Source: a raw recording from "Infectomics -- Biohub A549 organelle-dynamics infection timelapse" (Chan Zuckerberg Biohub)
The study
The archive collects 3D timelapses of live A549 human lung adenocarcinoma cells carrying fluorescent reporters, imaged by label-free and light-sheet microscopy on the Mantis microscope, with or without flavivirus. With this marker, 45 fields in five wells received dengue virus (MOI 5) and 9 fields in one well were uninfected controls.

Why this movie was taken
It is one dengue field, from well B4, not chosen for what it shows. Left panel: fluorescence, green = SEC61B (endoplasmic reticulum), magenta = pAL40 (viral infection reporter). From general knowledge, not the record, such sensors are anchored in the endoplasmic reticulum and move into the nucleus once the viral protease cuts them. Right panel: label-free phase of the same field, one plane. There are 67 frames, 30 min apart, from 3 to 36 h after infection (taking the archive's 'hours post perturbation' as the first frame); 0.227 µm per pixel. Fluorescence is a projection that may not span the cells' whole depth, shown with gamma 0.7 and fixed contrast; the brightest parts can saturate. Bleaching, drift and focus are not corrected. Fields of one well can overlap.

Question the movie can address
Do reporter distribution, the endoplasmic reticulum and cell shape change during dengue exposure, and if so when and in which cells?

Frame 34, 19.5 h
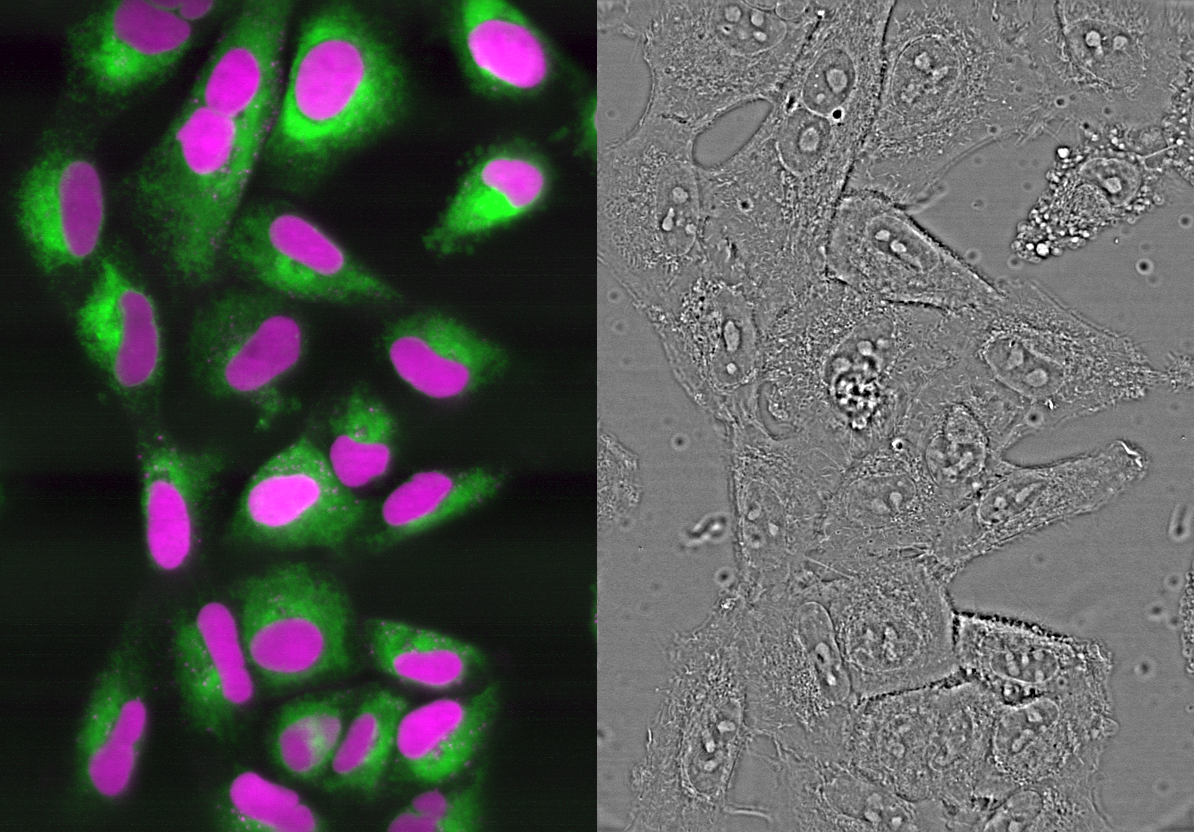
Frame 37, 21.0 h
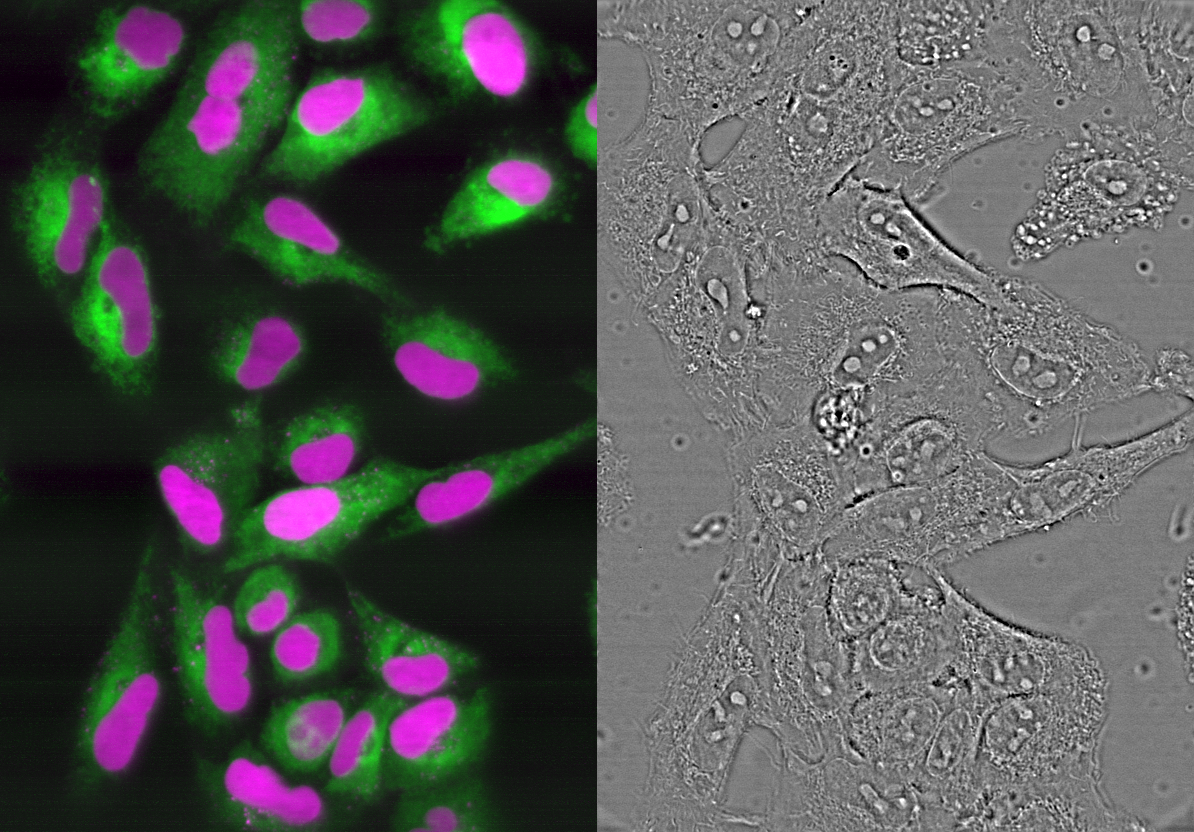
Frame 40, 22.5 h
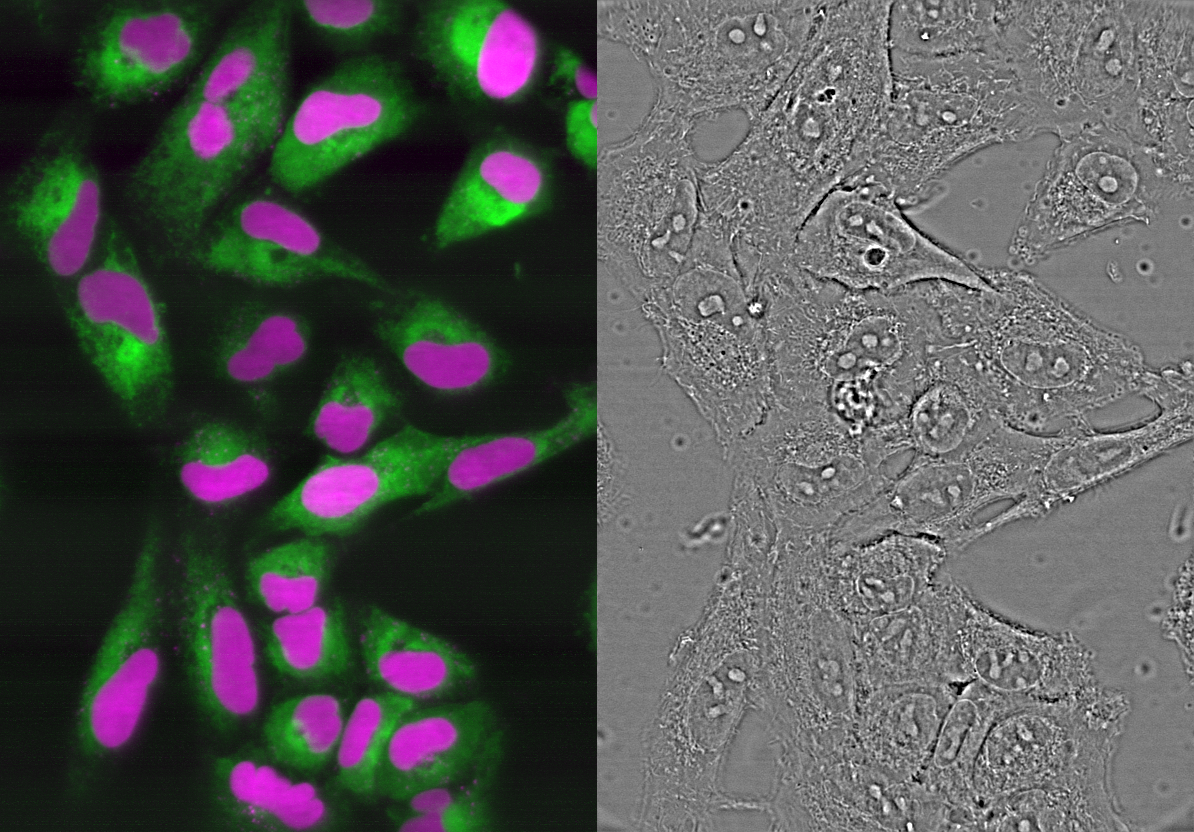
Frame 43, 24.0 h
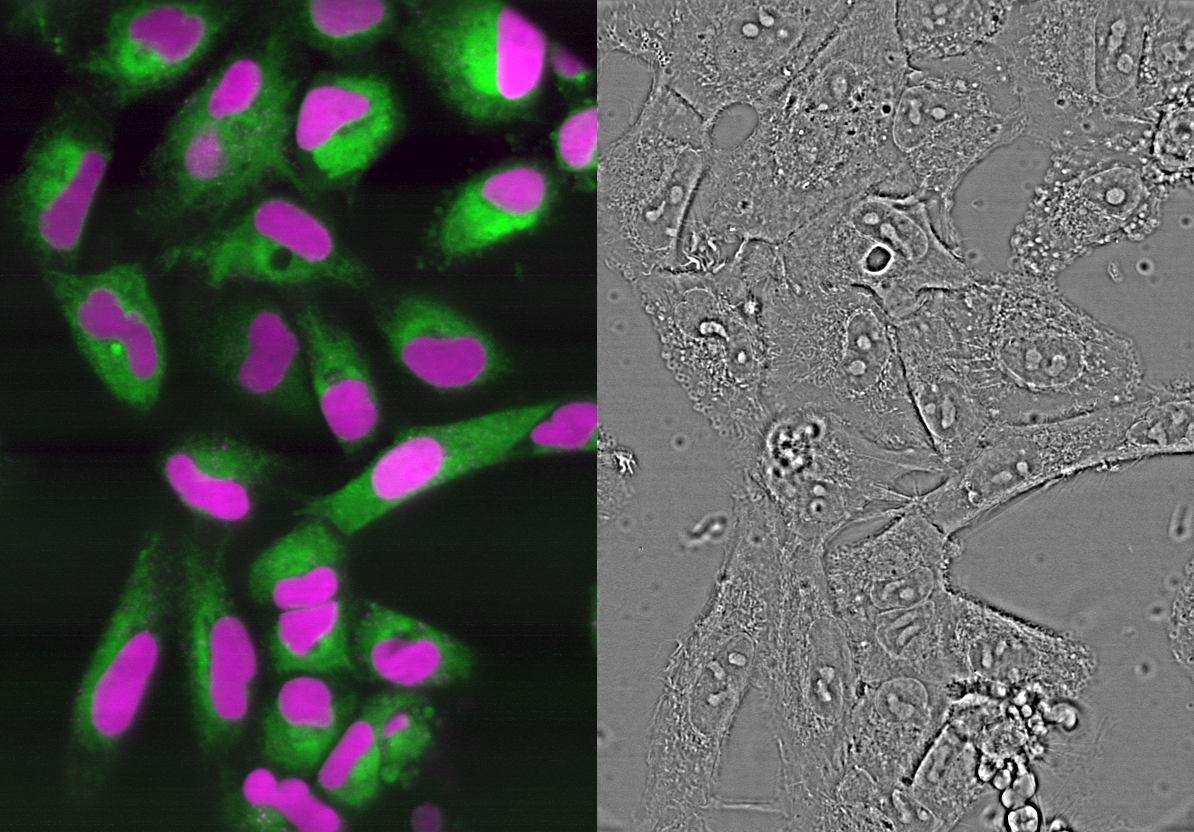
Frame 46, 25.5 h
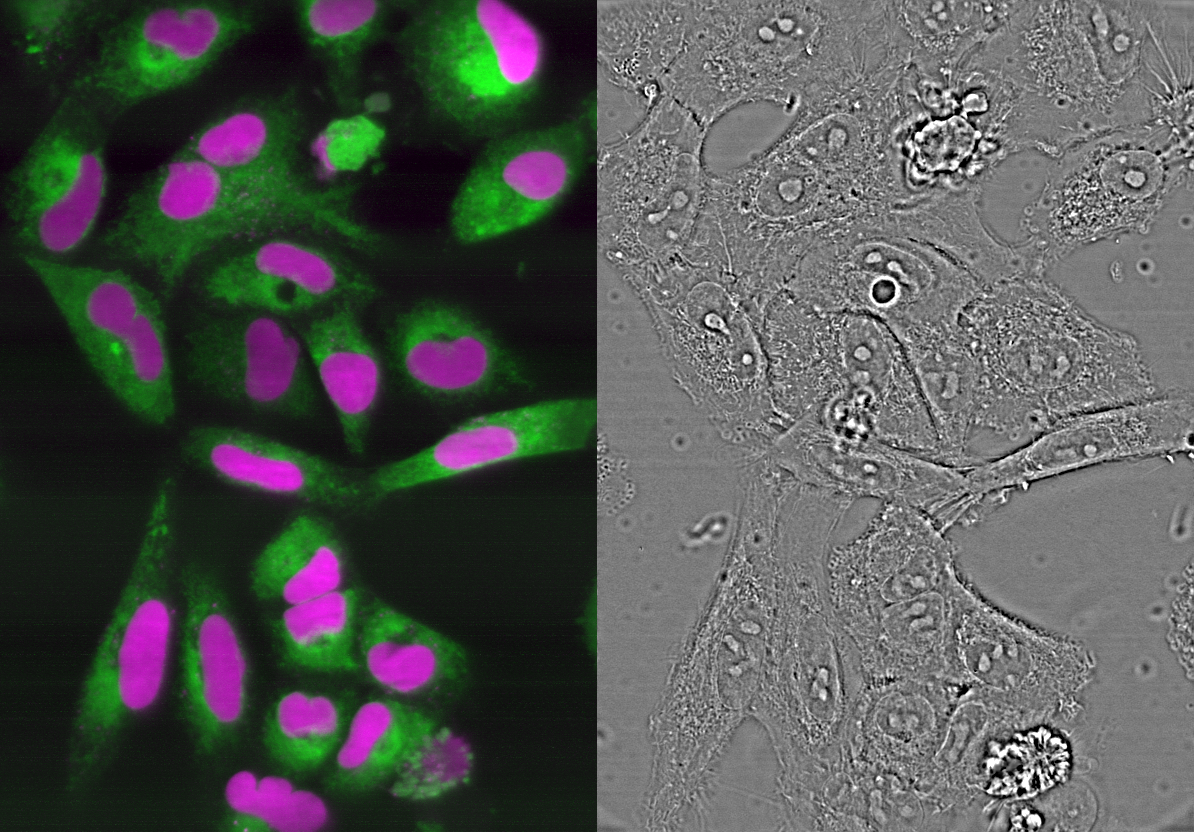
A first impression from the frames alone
Two nuclei in one cytoplasm dim in pAL40 one after the other as SEC61B rises over each. Seen: the upper nucleus dims around 21.5 h and recovers. The lower nucleus then becomes pale and hazy around 23.5 to 24.5 h and is bright again by 25.5 h. SEC61B rises over the affected nucleus each time, and the cytoplasm shows no clear gain of reporter. Both nuclei share one cytoplasm, so a cell-wide change in reporter supply or import cannot explain a one-nucleus dip. Inference: endoplasmic reticulum slides over or presses into a thinned nucleus. A small local envelope rupture diluted into a very large cytoplasm is not fully excluded.

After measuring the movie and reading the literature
Paired nuclei dim, probably by moving in depth
In one dengue-exposed cell, two nuclei each fade and recover within a few hours while endoplasmic reticulum signal appears over them, most likely because they shift or tilt in depth relative to the imaged layer, although pressure from neighbouring organelles cannot be separated without the raw 3D stack.

The test that would decide this, nuclear volume and height in the raw z-stack, cannot be run here, and 0 of 51 reporter-bright tracks in three other dengue fields show the full pattern. The claim therefore covers two nuclei in one cell.

In that cell the observation holds for both nuclei. pAL40 falls from 0.76 to 0.48 (upper, 22 h) and from 0.82 to 0.39 (lower, 24 h), reaching 0.68 and 0.65 by 27 h. SEC61B over each nucleus rises in opposition, to 0.70 and 1.11 of nearby cytoplasm. The dips overlap, however: the lower nucleus also shrinks and dims during the upper one's dip. Neighbours as a group and field sharpness are steady.

What is seen fits depth or tilt. The outlines nearly halve and grow back, whereas a flattened nucleus should widen. In phase, granular cytoplasm replaces the crisp envelope, which then returns. The same nuclei are also covered by SEC61B at 3-7.5 h. At that stage pAL40 is still largely outside the nuclei, and cover goes with more pAL40 over the nucleus (r = 0.93 and 0.77, nine frames each). Later, with pAL40 nuclear, cover goes with less. Overlap predicts this reversal.

Some measurements go against a purely geometric account. When outline and SEC61B are nearly restored (frames 46-47), pAL40 is still 0.55-0.59. The lower nucleus's intensity does not correlate significantly with cover (p = 0.12). The upper nucleus gains pAL40 as the lower loses it (frames 40-43), as re-import could do. The missing cytoplasmic rise (0.040 to 0.038, against at least 0.065 predicted) argues against leakage in the first dip, but the test cannot decide the second. A third nucleus in this movie looks indented by an organelle mass, with SEC61B over it (frame 62), so the first reader's pressing idea is live.

I put a vertical shift or tilt at about 70%, organelle pressure at 20% and rupture at 6%. Overlap is seen; what moves, and why, is inferred. One uninfected cell shows SEC61B veiling its nucleus, by eye only, so nothing ties this to infection.

The projection can make this effect, since it converts vertical position into brightness. The record has no paper. The nearest work opened, PMC4962089, already warns that cells leaving focus mimic nuclear loss; PMC9640912 scales dengue reporter to the ER marker in the same nuclear circle. What remains is a caution: check a falling nuclear pAL40 against SEC61B cover and nuclear outline.

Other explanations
1. ER and organelles pressing on or folding a thinned nucleus (first reader), about 20%. For: SEC61B overlap; granules and dark droplets lie over or beside the nuclei; another nucleus in this movie becomes a crescent beside such a mass, with SEC61B overlap (frame 62). Against: a vertically flattened nucleus should widen, but these outlines nearly halve. Side pressure or tilt is not excluded. Untested: nuclear height.
2. Reversible envelope rupture, about 6%. For: pAL40 recovery lags the outline; the upper nucleus gains (integrated 798 to 1234) while the lower loses (1217 to 577) over frames 40-43, as re-import from a shared pool could do. Against: over frames 34-39 the pair loses 2610 units, which would raise cytoplasm by 0.065-0.174 if spread over 40,000 (assumed) to 15,000 (measured patch) px; observed 0.040 to 0.038. For the second dip the net loss is too small for this test to decide. A maximum projection would also weaken it. Leakage alone would not place membrane-bound SEC61B over the nucleus.
3. Stage focus, illumination, bleaching or saturation as the main cause, about 3%. Against: checks. A smaller shared decline may add.
4. Cell-wide change in supply or import, about 1% as the main cause: minima 2 h apart. It could contribute to the slow lag.

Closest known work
Nearest, PMC4962089 (opened at passages): says highly mobile cells may temporarily move out of focus, giving transient falls in nuclear intensity unrelated to rupture, and normalises to H2B-GFP. Same: a rupture-like dip from depth. Differs: lamin-deficient model cells, no ER marker, no paired nuclei.
PMC9640912 (opened at passages): dengue protease reporter with ER marker; scales the reporter to ER signal in the same nuclear circle because of non-specific nuclear fluorescence. Same correction principle; no one-nucleus dip in the passages read.
PMC12336820 (opened at passages): same reporter design, nothing on this in those passages.
PMC4726213 (not opened, abstract only): nuclear vertical shape is more uniform in monolayers than in isolated cells.
Left as new: only an example, that two nuclei in one cell do this at different times.

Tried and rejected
Pixelwise pAL40-SEC61B anticorrelation inside nuclei: negative in every frame, so not a test. The within-nucleus gradient against rupture: lower-nucleus CV is 0.196 at frame 43, but 0.147 already at frame 34 and 0.098-0.134 at 46-49, so only weak support. Edge sharpness: lower for the lower nucleus (0.098-0.114 at frames 41-43 against 0.131) but hardly changed for the upper (0.120-0.132 against 0.135). Control ER index dropped, ring leaves the cell. Dividing control cell not used. Earlier look-alike frame 52 misses the outline criterion (0.83). Earlier statement that there was no nuclear reporter at 3-7.5 h withdrawn: pAL40 over those nuclei is 0.12-0.25, similar to cytoplasm.

